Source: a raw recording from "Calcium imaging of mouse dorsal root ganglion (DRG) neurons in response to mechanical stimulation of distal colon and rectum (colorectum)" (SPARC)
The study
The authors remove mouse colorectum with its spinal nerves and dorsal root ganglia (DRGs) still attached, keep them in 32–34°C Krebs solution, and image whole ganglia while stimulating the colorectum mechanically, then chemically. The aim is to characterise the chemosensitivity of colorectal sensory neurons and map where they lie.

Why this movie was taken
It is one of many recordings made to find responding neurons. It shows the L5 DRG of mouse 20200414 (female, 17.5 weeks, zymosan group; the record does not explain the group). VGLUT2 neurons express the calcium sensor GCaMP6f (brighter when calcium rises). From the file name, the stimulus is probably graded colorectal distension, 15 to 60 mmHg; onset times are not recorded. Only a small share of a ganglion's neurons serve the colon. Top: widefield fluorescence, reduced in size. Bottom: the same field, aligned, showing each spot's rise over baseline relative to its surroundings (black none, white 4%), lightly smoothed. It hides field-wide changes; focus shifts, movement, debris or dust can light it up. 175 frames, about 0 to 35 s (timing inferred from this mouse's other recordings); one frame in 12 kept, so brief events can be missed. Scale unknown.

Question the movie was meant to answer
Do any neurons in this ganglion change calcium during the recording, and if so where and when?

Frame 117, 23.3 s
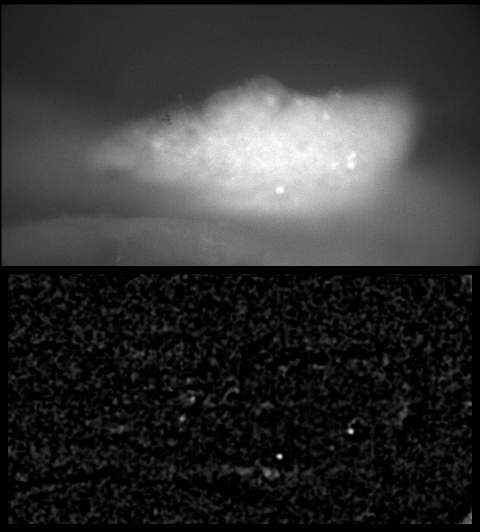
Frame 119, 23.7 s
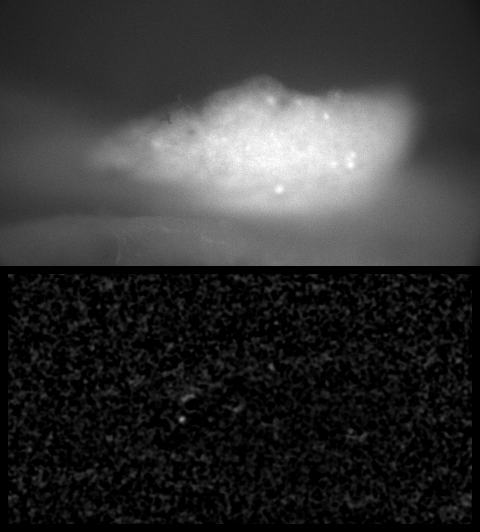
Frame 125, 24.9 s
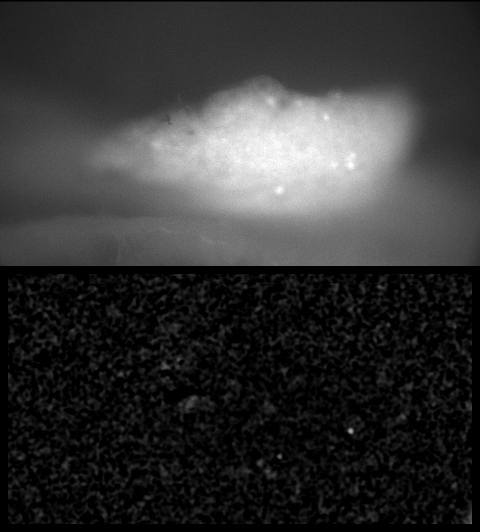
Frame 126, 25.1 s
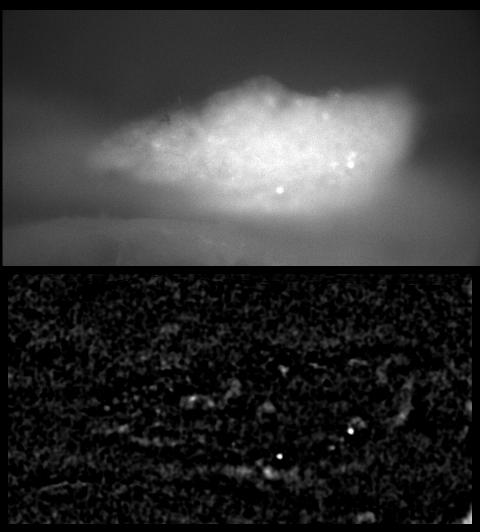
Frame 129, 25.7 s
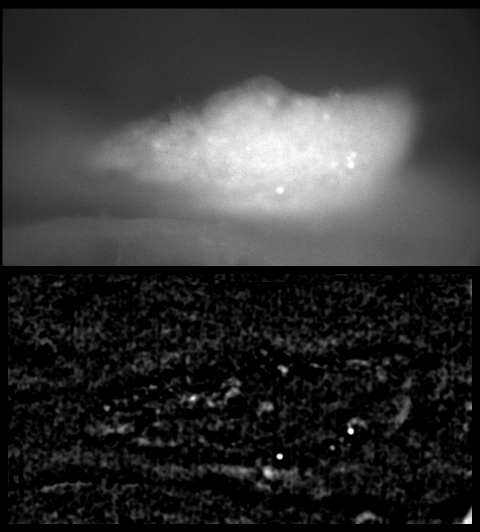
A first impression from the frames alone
A probable L5 neuron raises its calcium late in the third hold and stays active across the tissue's return. Seen: a compact spot appears about two seconds into a still hold, builds over about half a second, stays near 2% above its surroundings, keeps its place and strength when the ganglion steps back at about 23.5 s (clear at 23.7 and 23.9 s, when the two strongest movement-linked spots have collapsed), then fades at 24.1-24.3 s while the tissue is still. Earlier notes record a transient at the same place in other recordings of this ganglion. Known: GCaMP6f rises with somatic calcium after spikes, and colonic afferents are rare in L5. Inferred: an afferent firing repeatedly with low resting fluorescence. The late onset and the end within about a second of the return fit slow recruitment by distension, but spontaneous firing or a non-colonic cell fits too.

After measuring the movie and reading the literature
One L5 cell lights up, cause undecided
One small cell in a mouse L5 sensory ganglion really did light up for about 3.5 seconds during one of four probable colon stretches, but it stayed quiet in the others and was also active in two recordings made with a different stimulus, so the stretch cannot be named as the cause and firing in occasional bouts is slightly the better guess.

First, what is missing: no pressure trace, stimulus-free recording or nerve block comes with these movies, so the cause of this event is untested. What follows concerns one cell and one bout.

The reported spot is real. A round patch about one small soma wide rises to 2% above its surroundings from frame 104, holds to 117, persists at about 1.5% through the tissue's return at 118, and is gone by 122. It is the largest compact change in the ganglion, about 11 sd. When the tissue jumps 4-5 px against the camera, the spot stays with the tissue to within half a pixel, and it rises and falls while the tissue is still. A second recording of the same ganglion lights the same position, within 0.3 px, by 3.4%. I take this as calcium in one cell, very probably a neuron; spikes are inferred. Map smoothing and frame skipping could not produce it, since it appears in the top panel for 17 consecutive frames.

Whether distension drove it is undecided. The image borders reveal four holds of growing displacement, matching the published five-second steps of 15 to 60 mmHg. The cell answers one of the four. In holds one and two the same event would stand out at about 10 sd; a delayed copy in the larger fourth would reach 9 sd, though an immediate response there is less firmly excluded. The other distension file shows nothing in its third hold, but it is another focal plane and may or may not be a separate sweep.

The shear recordings lean towards bouts of ongoing firing, but only lean. Before the displacement that probably marks flow, the place is unusually active in two of four recordings: top 4.6% and top 0.1% of 1,953 positions. In both distension files it is ordinary beforehand, and all four together give 1.9%, 2.3% or 19% depending on the measure. I therefore put ongoing bouts at about one half.

The main rival is a high-threshold colonic afferent. Guo and colleagues found only seven L5 colorectal afferents, all high-threshold, and this bout starts in a hold and ends with its release, which a randomly placed bout would do 15% of the time. But such cells should respond at 60 mmHg. Fatigue, colon contraction or flow sensitivity could each bend the profile.

The source paper used younger males, so it does not contain this cell. Spontaneous transients in DRG neurons under inflammation are published. What remains is an ordinary single-cell event and a caution: one response in one of four steps does not class a cell as distension-sensitive.

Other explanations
1. High-threshold colorectal afferent recruited slowly in hold 3 (about 25%). For: starts within a hold and ends soon after its return; a randomly placed bout of this length would do so 15% of the time, so coincidence is possible but not free. All seven L5 colorectal afferents in Guo 2019 were high-threshold muscular. Against: no delayed response in the larger hold 4, none seen in Lyr2_2d, and activity in the shear files. Fatigue after hold 3 could rescue it; untested.
2. Neuron driven by mucosal flow or a contraction of the colon (about 15%). For: most of the Lyr1_3s-S rise begins around the displacement step at frame 35; in Lyr2_2d another cell (157,244) starts at frames 113-116, late in hold 3, and another (151,282) rises in the gap. Against: weaker excursions before flow.
3. Movement, focus, dust or debris (about 5%). For: rings and crescents appear with each shift. Against: fixed to tissue, changes while still, sharpness constant through the rise (1.60-1.61), recurs at the same place.
4. Non-neuronal cell or light scattered from a deeper cell (about 5%): not excluded by imaging alone; the compact profile argues against deep scatter.

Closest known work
Nearest: PMC6513768 (Guo 2019; passages opened). Same laboratory, preparation and stimuli; 791 colorectal afferents, seven in L5, all high-threshold muscular. Same: a rare L5 cell active at a higher step. Differs: one step only, and activity in shear files; Guo's medium contained nifedipine and indomethacin, the medium in PMC7991386 lists neither.
PMC11017743 (passages opened): spontaneous calcium transients in L4 DRG neurons in inflammatory pain models in vivo, silenced by lidocaine. Differs: GCaMP6s, paw or joint, in vivo; here no block.
PMC7991386 (opened): single-spike transients average 1.31 s; a 3.5-s plateau fits repeated spikes.
PMC3791392 (passages opened) and PMC9543404 (passages opened): stretch- or distension-evoked activity of colon afferents; no delayed responder in the passages read.
Left as new: only this one cell's mixed profile, in one ganglion.

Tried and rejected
Withdrawn from my first version: the rank of 3rd of 613 in frames 1-12 of Lyr1_3s-S, because I chose that window after seeing a blip there; also the 6-9 sd values for blips, whose frames were picked from the trace. Replaced by fixed pre-displacement windows in four files. An earlier ranking at fixed windows gave 13th of 649 and 4th of 665 in the shear files, but 413th of 867 and 705th of 743 in the distension files.
Could processing have made it? The bottom map is smoothed, but the rise is in the unsmoothed-in-time top panel. Keeping one frame in 12 cannot create a 17-frame plateau; it can hide brief events and blur onset to 0.2 s. Alignment could create edge artefacts at shifts, not a round spot changing while still.
Simultaneity of Lyr1_2d and Lyr2_2d: step times agree within a frame, but fast brightness does not clearly correlate (ganglion -0.06, background 0.30). Unresolved: absence in Lyr2_2d may be a failed repeat or a focal-plane effect. A slow rise there in hold 4 is within movement noise.
Small offset in hold 4 of the main movie (0.4-0.8%) is within movement noise. A first hold-4 test returned not-a-number and was repeated. Transient hits in other L5 mice were not followed up.

